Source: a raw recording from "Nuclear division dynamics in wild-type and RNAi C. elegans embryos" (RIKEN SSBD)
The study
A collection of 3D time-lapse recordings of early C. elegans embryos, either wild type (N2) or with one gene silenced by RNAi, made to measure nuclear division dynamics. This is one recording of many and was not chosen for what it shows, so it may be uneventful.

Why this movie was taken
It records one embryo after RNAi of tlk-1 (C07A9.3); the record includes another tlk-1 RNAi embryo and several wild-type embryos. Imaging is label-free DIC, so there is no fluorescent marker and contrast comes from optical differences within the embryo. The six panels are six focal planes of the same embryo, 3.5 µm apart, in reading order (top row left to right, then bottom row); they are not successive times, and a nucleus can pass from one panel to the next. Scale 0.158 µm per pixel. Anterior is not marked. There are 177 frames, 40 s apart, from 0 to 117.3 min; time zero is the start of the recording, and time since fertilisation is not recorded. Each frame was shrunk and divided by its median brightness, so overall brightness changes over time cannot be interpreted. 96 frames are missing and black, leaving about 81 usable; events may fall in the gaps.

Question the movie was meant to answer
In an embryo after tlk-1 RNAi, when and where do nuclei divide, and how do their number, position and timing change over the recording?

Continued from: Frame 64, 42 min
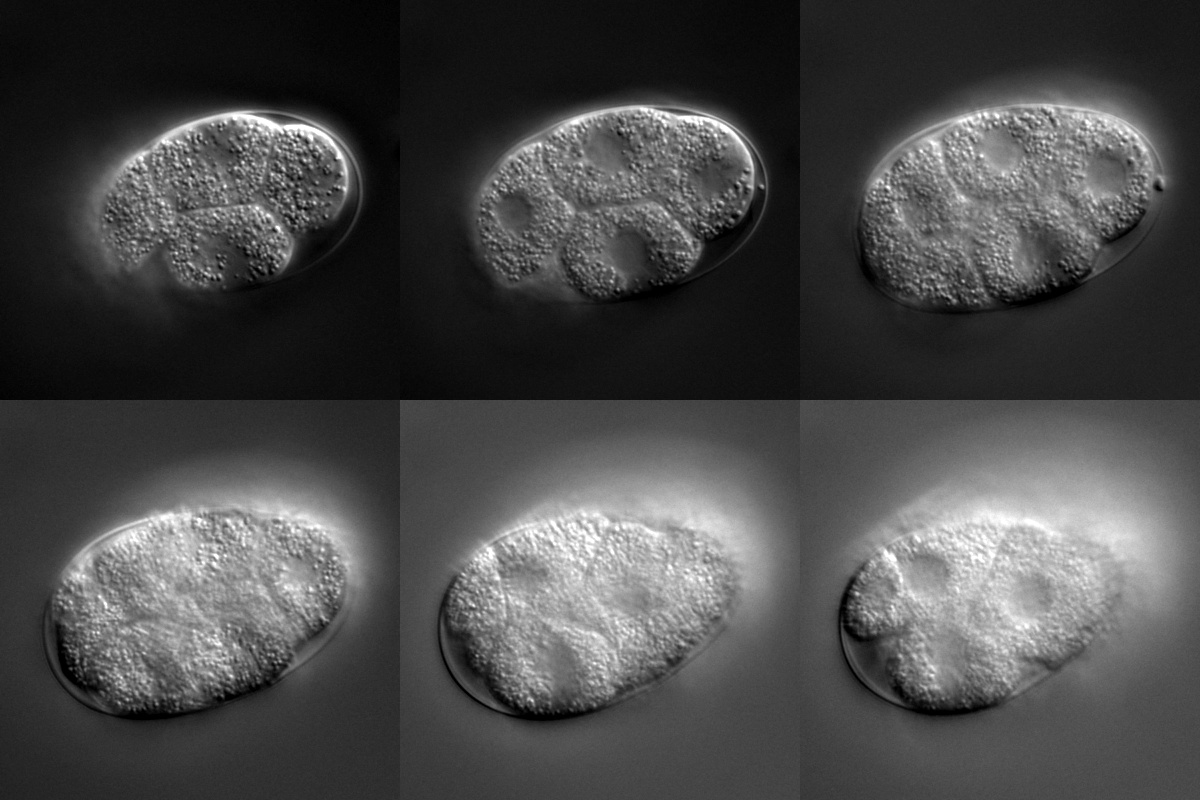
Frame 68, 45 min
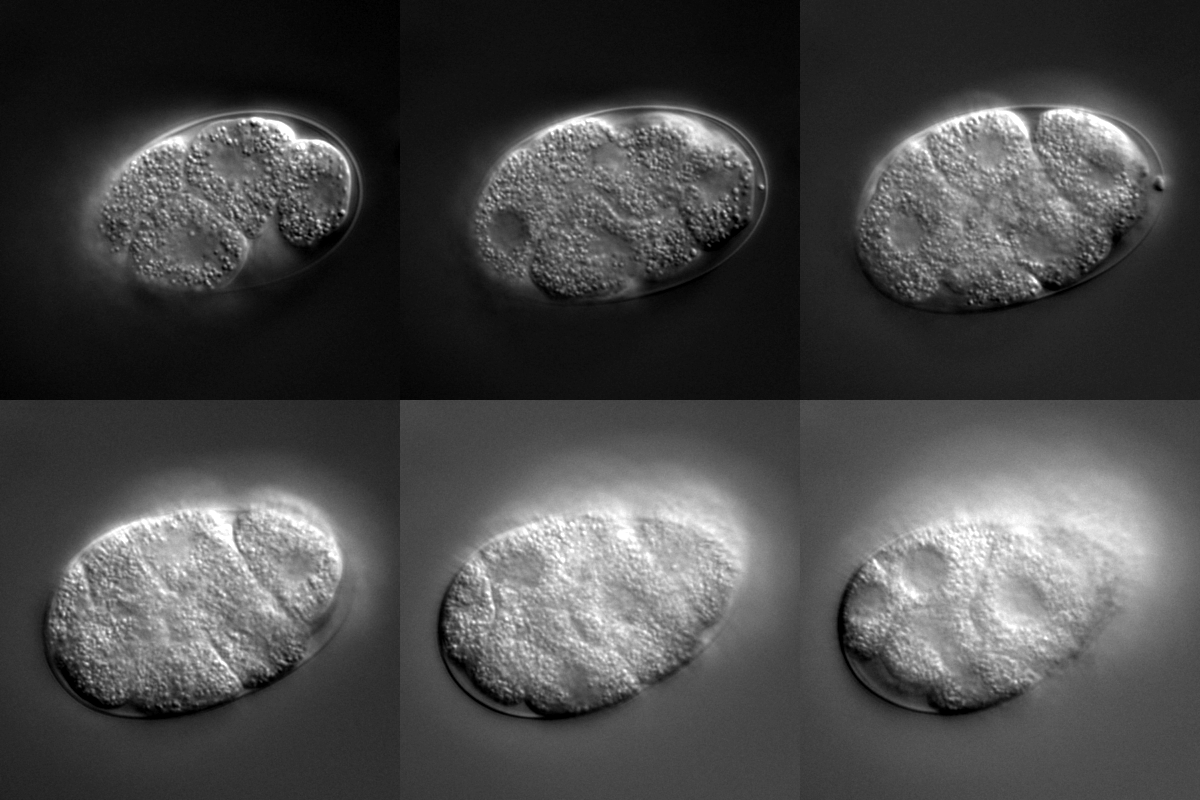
The AB lineage is going through its next division almost synchronously, taking the embryo from eight cells toward twelve. At 43 min the large AB nuclei were already losing their sharp outlines, most clearly in the cell opposite the polar-body side's upper pair, so envelopes were probably breaking down. By 45 min deep clefts cut between the anterior cells, new boundaries cross the middle planes, and smaller clear areas lie at separate depths, probably re-forming daughter nuclei. One upper cell's contents have spread posteriorly over C, while another rounded profile lies deeper and anterior, as a tilted division would produce. Not every furrow can be traced to closure.

C, E and MS still have round nuclei, so their slower cycles remain out of step with AB, as in wild type. A clear nucleus is now visible in the small posterior cell, strengthening its identity as P3 and a separate cell. The pattern shows no arrest after tlk-1 RNAi, though DIC cannot exclude lagging chromosomes.

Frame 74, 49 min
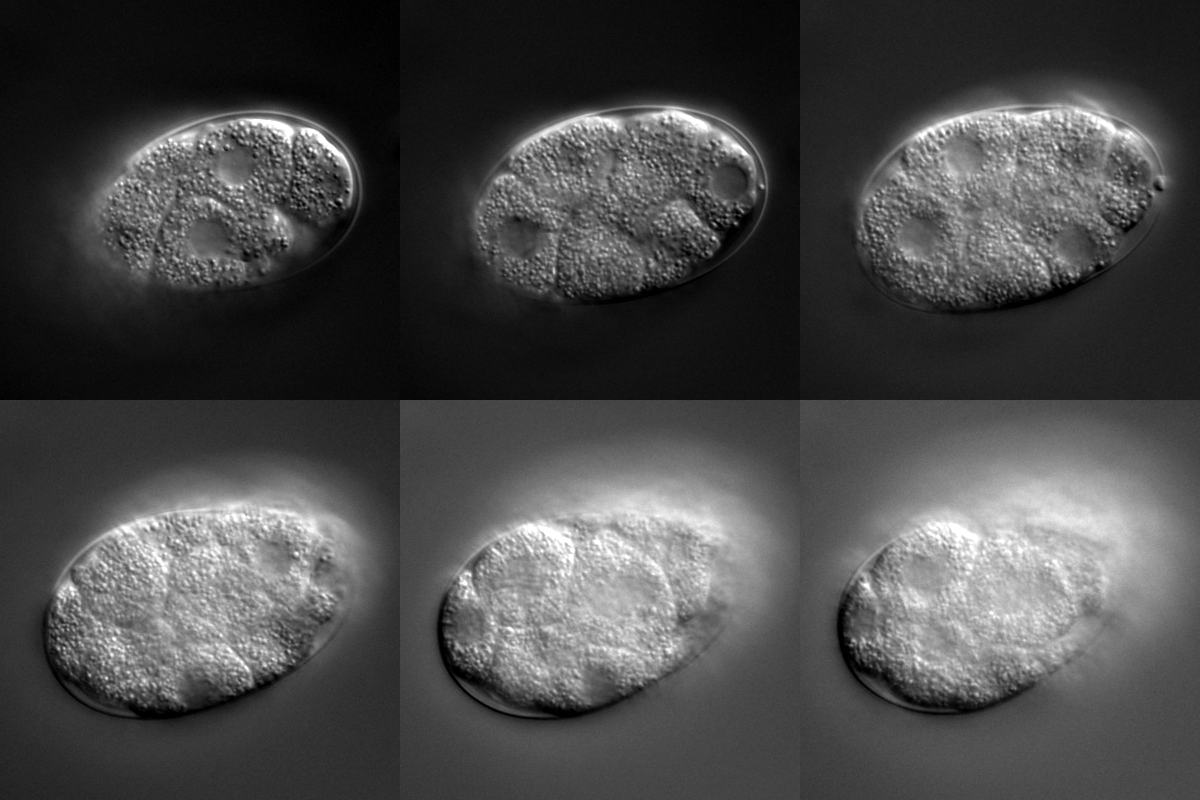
The AB lineage has finished its third post-zygotic round of division, leaving about twelve cells, and mitosis is now passing to MS and probably E. By 48 min crisp round nuclei have re-formed at several depths among the AB daughters, and they look fuller by 49 min. I can identify about seven of the expected eight. As these cells relax after cytokinesis, they flatten together: the anterior clefts narrow, and one daughter fills the gap between the upper cells.

In the deeper planes, MS rounds up and its nucleus, distinct at 45 min, gives way to a broad, poorly bounded clear zone, so its envelope is probably breaking down. E also bulges, with a sharper border against MS, and its nucleus enlarges by 48 min, then softens by 49 min, probably in late prophase. Neither shows a furrow. C and P3 keep round nuclei, with P3's clearer one plane higher. This AB, then MS/E, then C and P3 order matches wild type, so tlk-1 RNAi shows no evident arrest.

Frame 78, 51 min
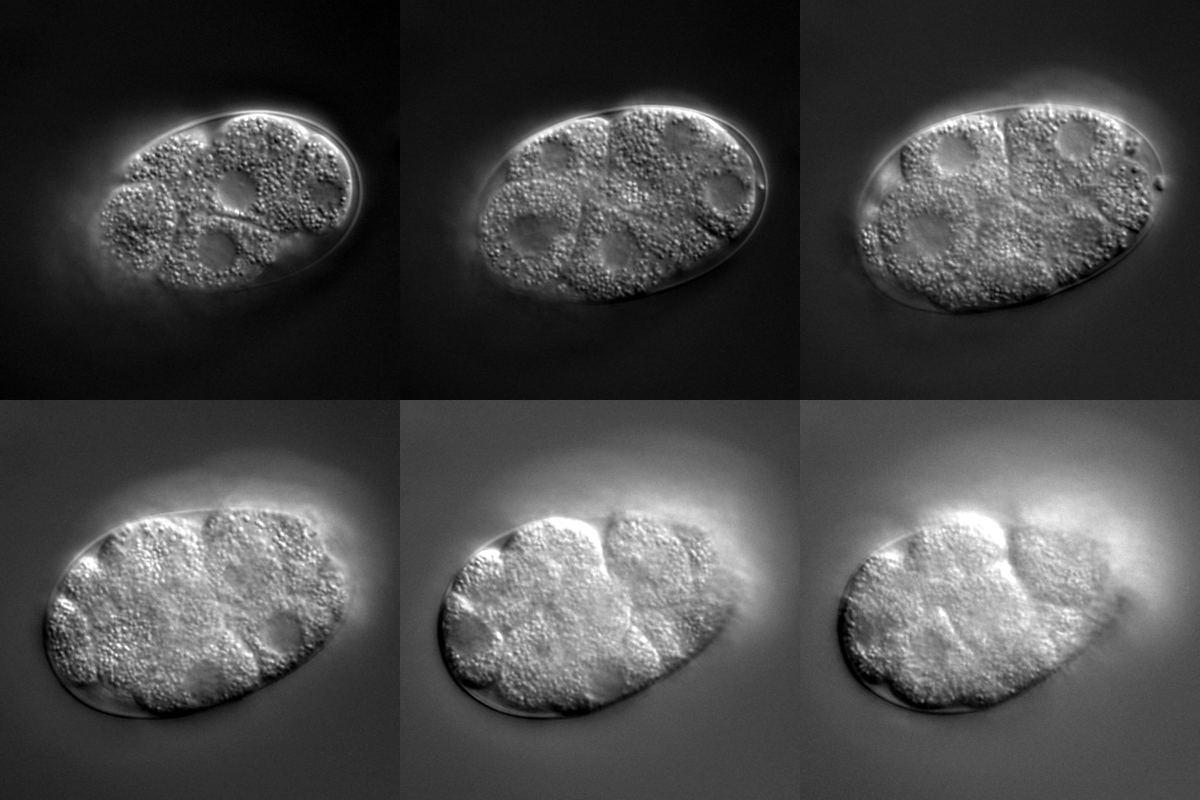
E and MS are now in division, about four minutes or more after the AB cells. The deep planes have lost both the round E nucleus and the broad MS clear zone, leaving granular cytoplasm with smaller, diffuse pale patches, as expected for envelope breakdown followed by spindle separation. A deep cleft with a sharp membrane now runs inward near the old E–MS border, through part of the former MS area, and a short oblique boundary appears in the deepest plane. These could be new furrows in MS and E, but rounding that deepens and shifts the old E–MS border could explain the main cleft, so I cannot assign daughters or count them yet.

The AB daughters keep crisp, round nuclei in interphase, some now visible one plane deeper. C rounds up against its neighbours and its nucleus becomes broader with a softer edge, probably in prophase, while P3's nucleus remains visible. The staggered lineage timing therefore continues, without a visible tlk-1 block.

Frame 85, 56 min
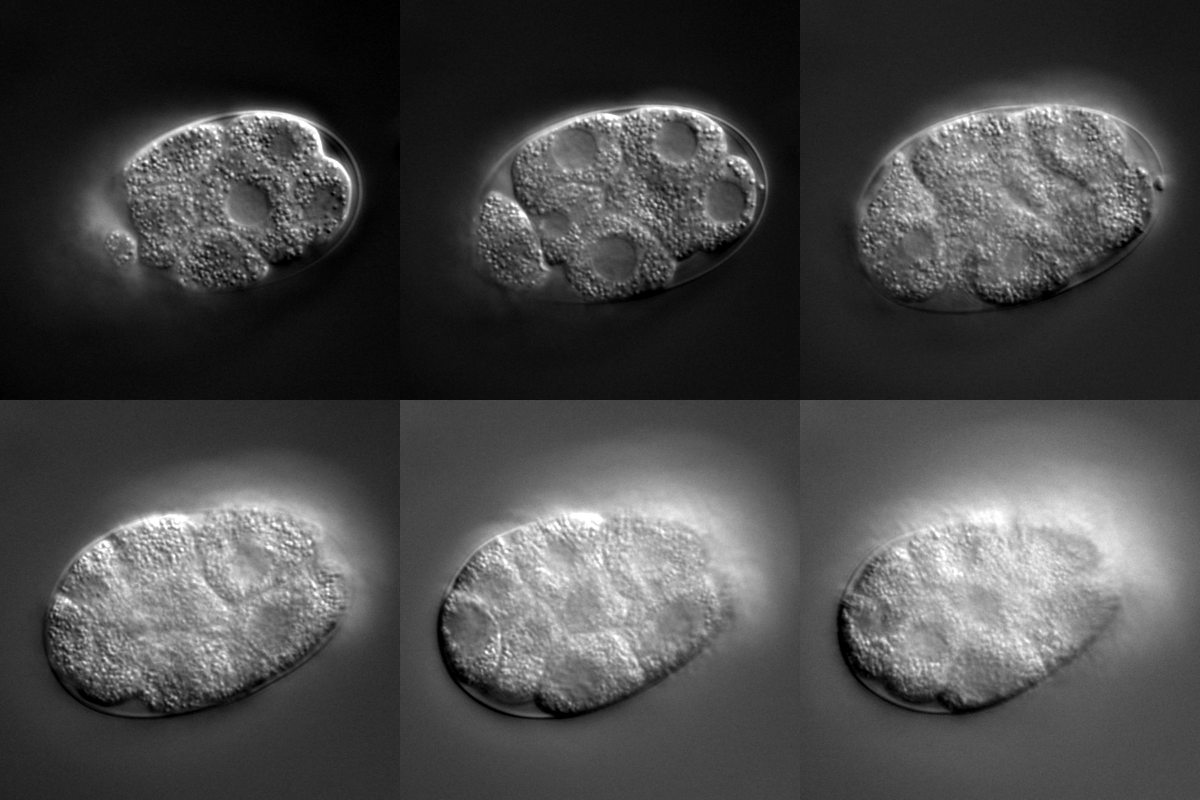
C has divided, shortly after E and MS. At 52 min its large nucleus was still present but soft-edged, supporting the prophase reading; by 55 min it was gone and the cell had drawn out irregularly. By 56 min a sharp cleft sets a posterior daughter apart, with a round nucleus one plane deeper, from an anterior daughter with a small re-forming nucleus. The small granular profile in the top plane is probably the rounded cap of the posterior daughter, though a bleb is possible.

Deeper, the E–MS cleft has relaxed and several pale, rounded nuclear areas have appeared, so E and MS have probably each divided and returned to interphase. That would make about 15 cells, although I cannot trace every boundary. P3 keeps a clear nucleus and lags behind C, as in wild type.

The upper AB nuclei have enlarged and their cells bulge apart anteriorly, probably approaching mitosis. No tlk-1 arrest is evident.

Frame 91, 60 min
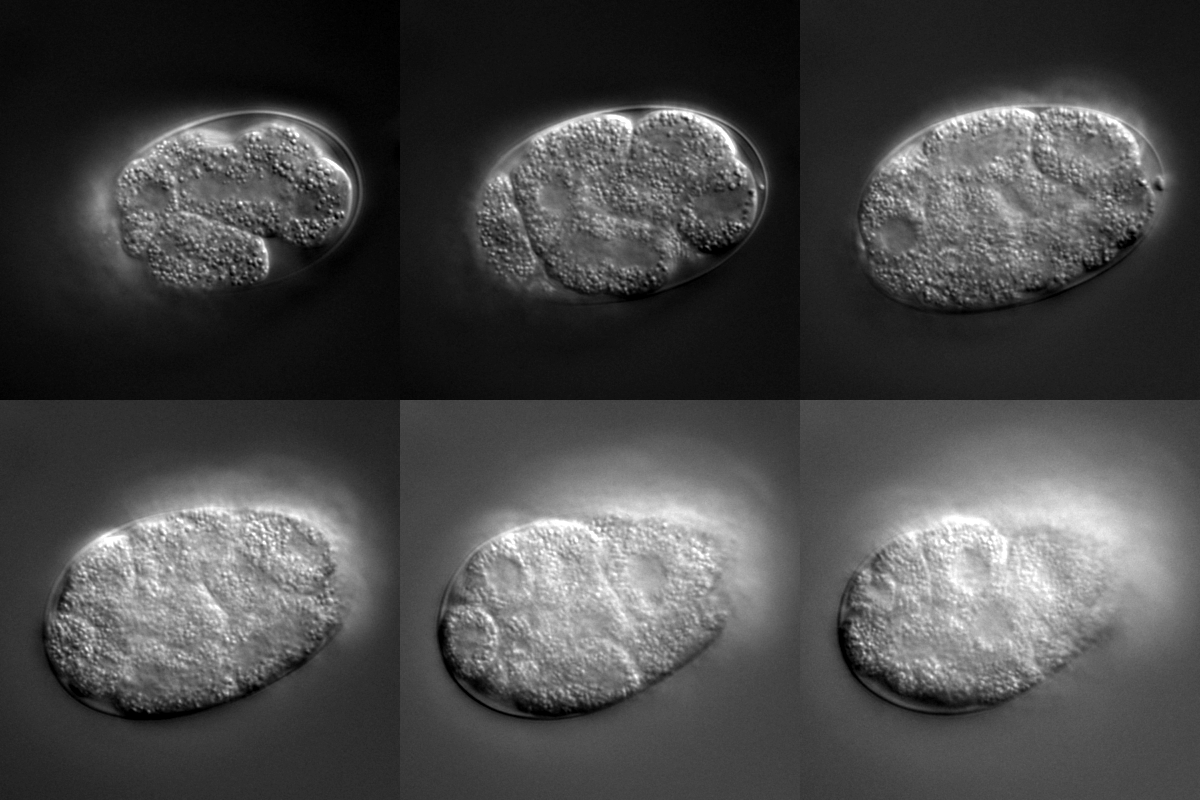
The AB-lineage cells have entered their next mitosis, the one that should take this lineage from eight cells to sixteen. The central upper cell shows the sequence best: its large nucleus is softening at 57 min, becomes an oblique ellipse by 59 min, and by 60 min is a long clear band along the embryo's axis, probably an anaphase spindle. A neighbouring cell one plane deeper stretches in the same direction as its round nucleus also becomes an elongated clear zone, and the other upper AB nuclei lose their outlines. Deep clefts open as these cells round up and lengthen, but I see no completed furrow.

C's anterior daughter remains in interphase, its growing nucleus reaching the top plane. Several deep nuclei stay round, probably including E or MS daughters. At the posterior end, a clear nucleus is lost by 59 min and a small ringed, rounded profile appears by 60 min. P3 dividing into P4 and D is possible, but I cannot trace that. AB nuclei still divide nearly together, with no evident tlk-1 arrest.

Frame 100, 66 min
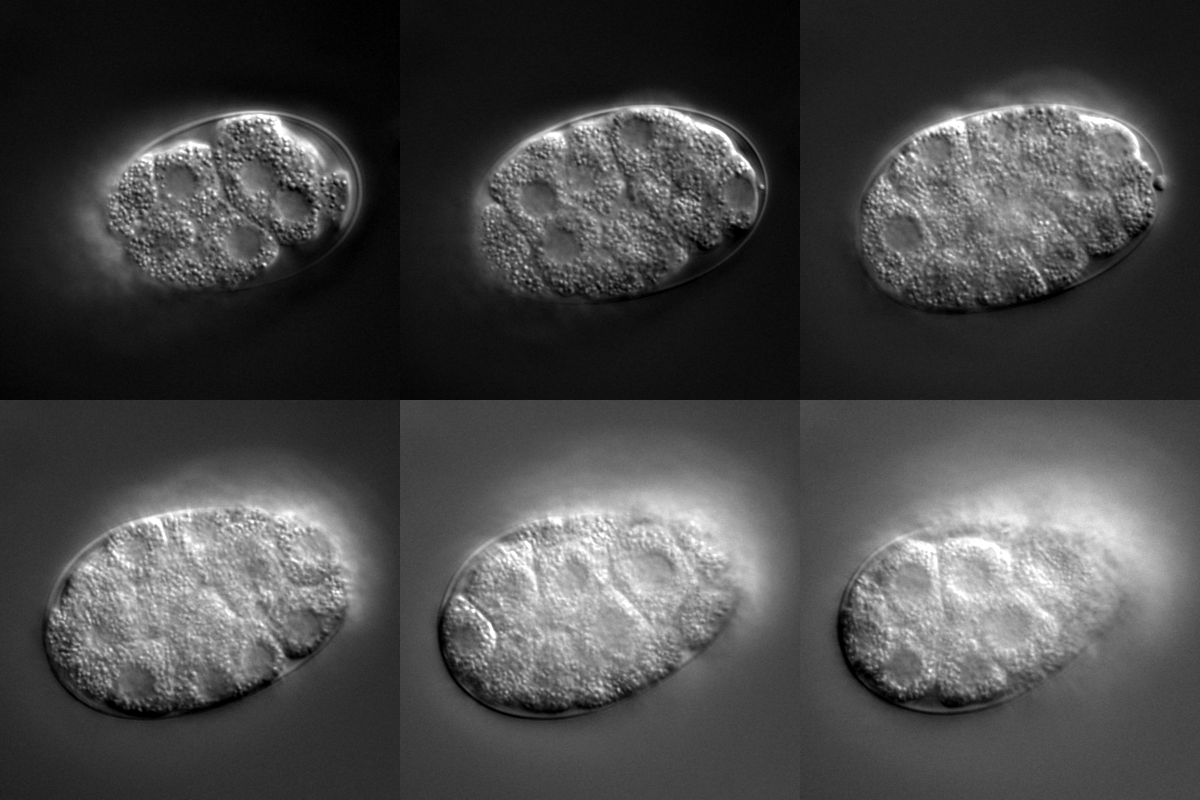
The AB lineage has completed its fourth division round, taking it toward sixteen cells and the embryo to roughly 23–24. The anaphase cells split quickly: by 61 min deep furrows divide the upper surface into rounded lobes, small pale nuclei appear by 62 min, and by 66 min they are large, round and crisp, so daughters have returned to interphase. As cortical tension relaxes, the lobes flatten and their clefts become shallower. Near the shell anteriorly, a small granular profile persists, probably the cap of a deeper AB daughter, while a smaller bleb nearby is transient.

Two upper anterior nuclei lie close together without a clear membrane between them. A tilted border is likeliest, though failed cytokinesis cannot be excluded.

The nuclei of C's posterior daughter and several deep cells stay round throughout. The small ringed posterior cell persists with a sharper border, so it is a real cell, P3 or its daughter P4; I still cannot identify D. Synchronous AB division again shows no evident tlk-1 arrest.

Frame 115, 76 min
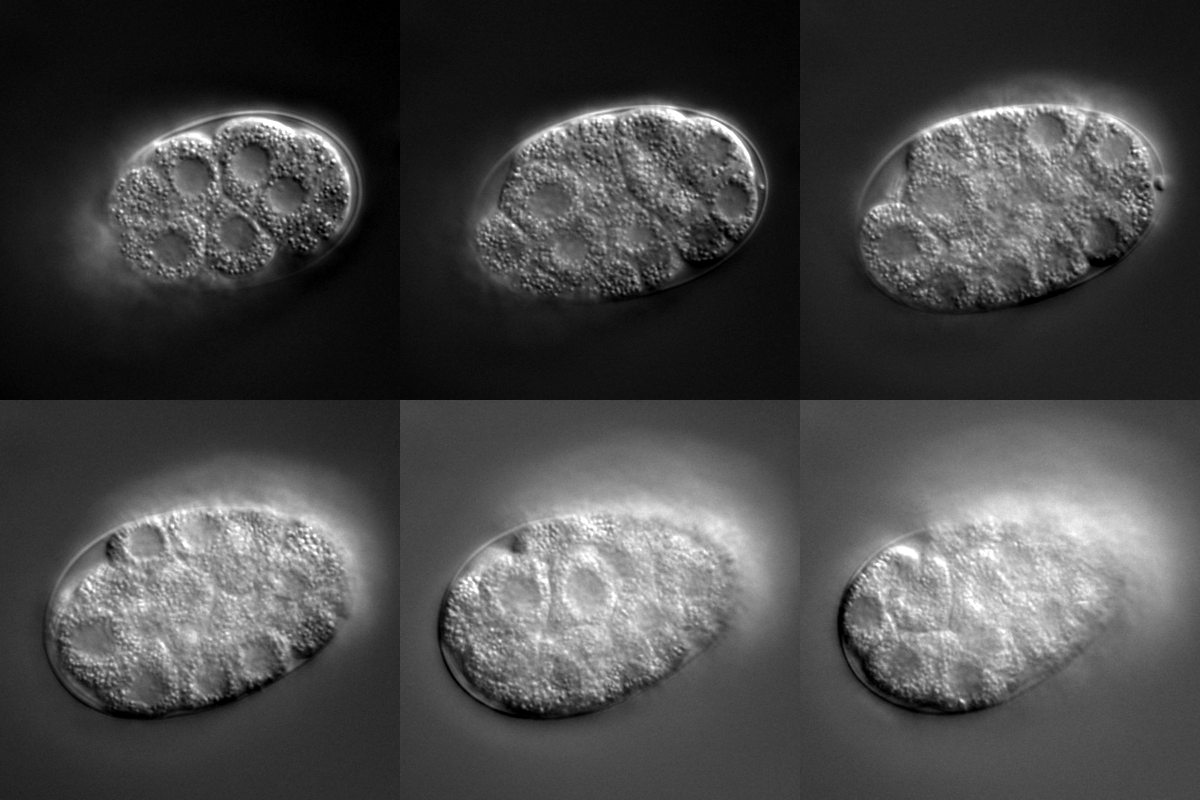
The AB lineage stays in interphase for this whole interval: its visible nuclei remain round and crisp, and no new furrow cuts the upper cells. Its cycle is lengthening, with more than ten minutes since nuclei re-formed, as in a wild-type embryo recorded in the same way, so this is not evidence of a tlk-1 delay. The two close upper anterior nuclei belong to separate cells: a straight border runs between them at 68–69 min and again at 72 min, so their cytokinesis did not fail.

Deeper, the two MS daughters divide. Their nuclei enlarge and soften by 69–70 min, and by 71 min the envelopes are gone and the anterior cell is drawn out. By 72 min a new cleft splits that cell, and smaller round nuclei appear over the next few minutes. That is about 22 minutes after MS itself entered mitosis. Two neighbours keep large, distinct nuclei throughout and are probably the slow-cycling E daughters; I see no clear ingression.

C's posterior daughter rounds up and separates from its neighbour, opening a gap beneath the shell, and its intact, enlarged nucleus suggests approaching mitosis. The small ringed P-lineage cell loses its outline in its earlier plane, but a small nucleated cell with a bright edge remains one plane deeper, so it has probably moved rather than disappeared. Anterior cells meanwhile spread against the shell.

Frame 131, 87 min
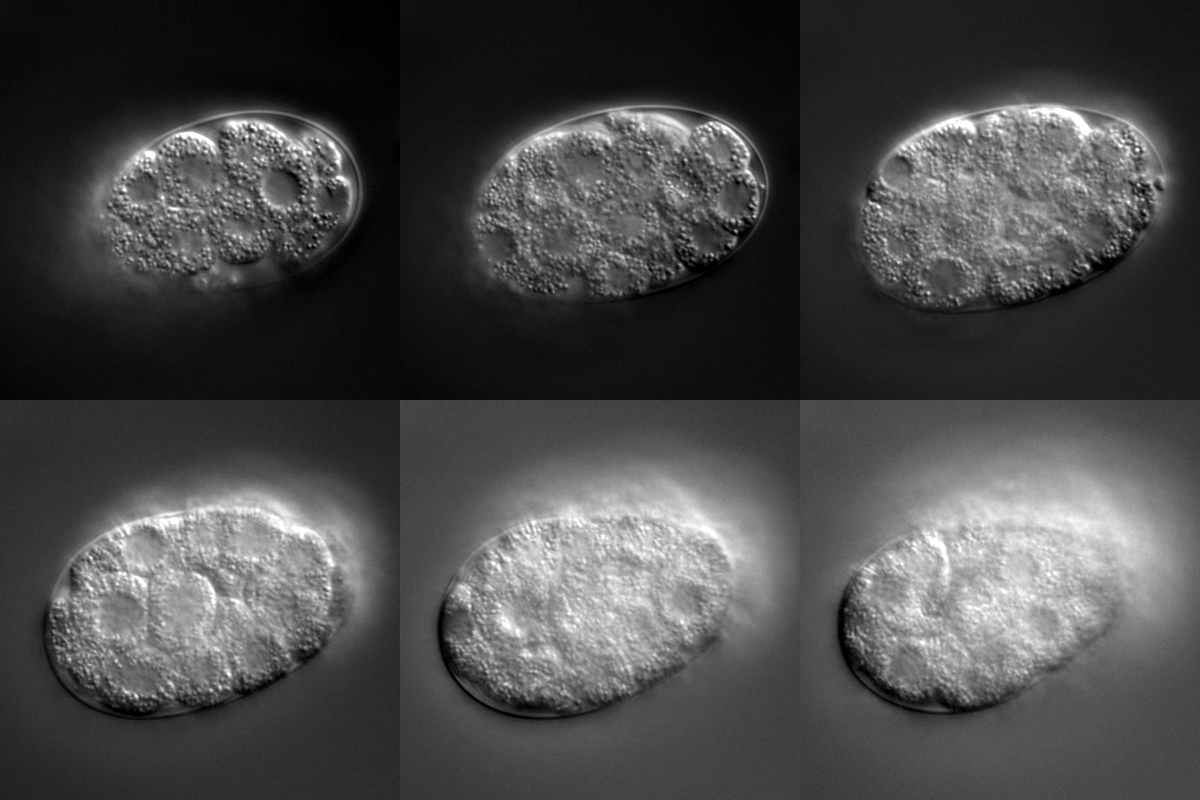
The E daughters are probably beginning gastrulation. From 76 to 79 min their two large nuclei lay in the fifth plane, but by 82 min these sharply bordered cells are distinct one plane higher, about 3.5 µm further in, and they stay there at 87 min. The upper AB nuclei remain in the top plane, so focus drift alone is unlikely. In wild type, Ea and Ep internalise from the ventral side at about the 26-cell stage, with contractile actomyosin flow at their outer surface and neighbours extending over them (PMC3583717). A curved cleft in the deepest plane may mark this closing surface, though I see no apical constriction directly.

Both C daughters probably divide between 77 and 82 min: their large nuclei are gone by 79 min, the gap beneath the shell closes, and smaller round nuclei occupy the posterior at different depths.

The AB lineage then approaches its next mitosis. Between 85 and 87 min several upper nuclei shrink or lose their outlines, while one anterior nucleus stays crisp, so synchrony is loosening; a clear membrane at 82 min separates that cell from its neighbour. No furrow is clearly complete. The cycle has lasted about 28 minutes, close to about 26 in a wild-type embryo recorded in the same way, with no evident tlk-1 arrest.

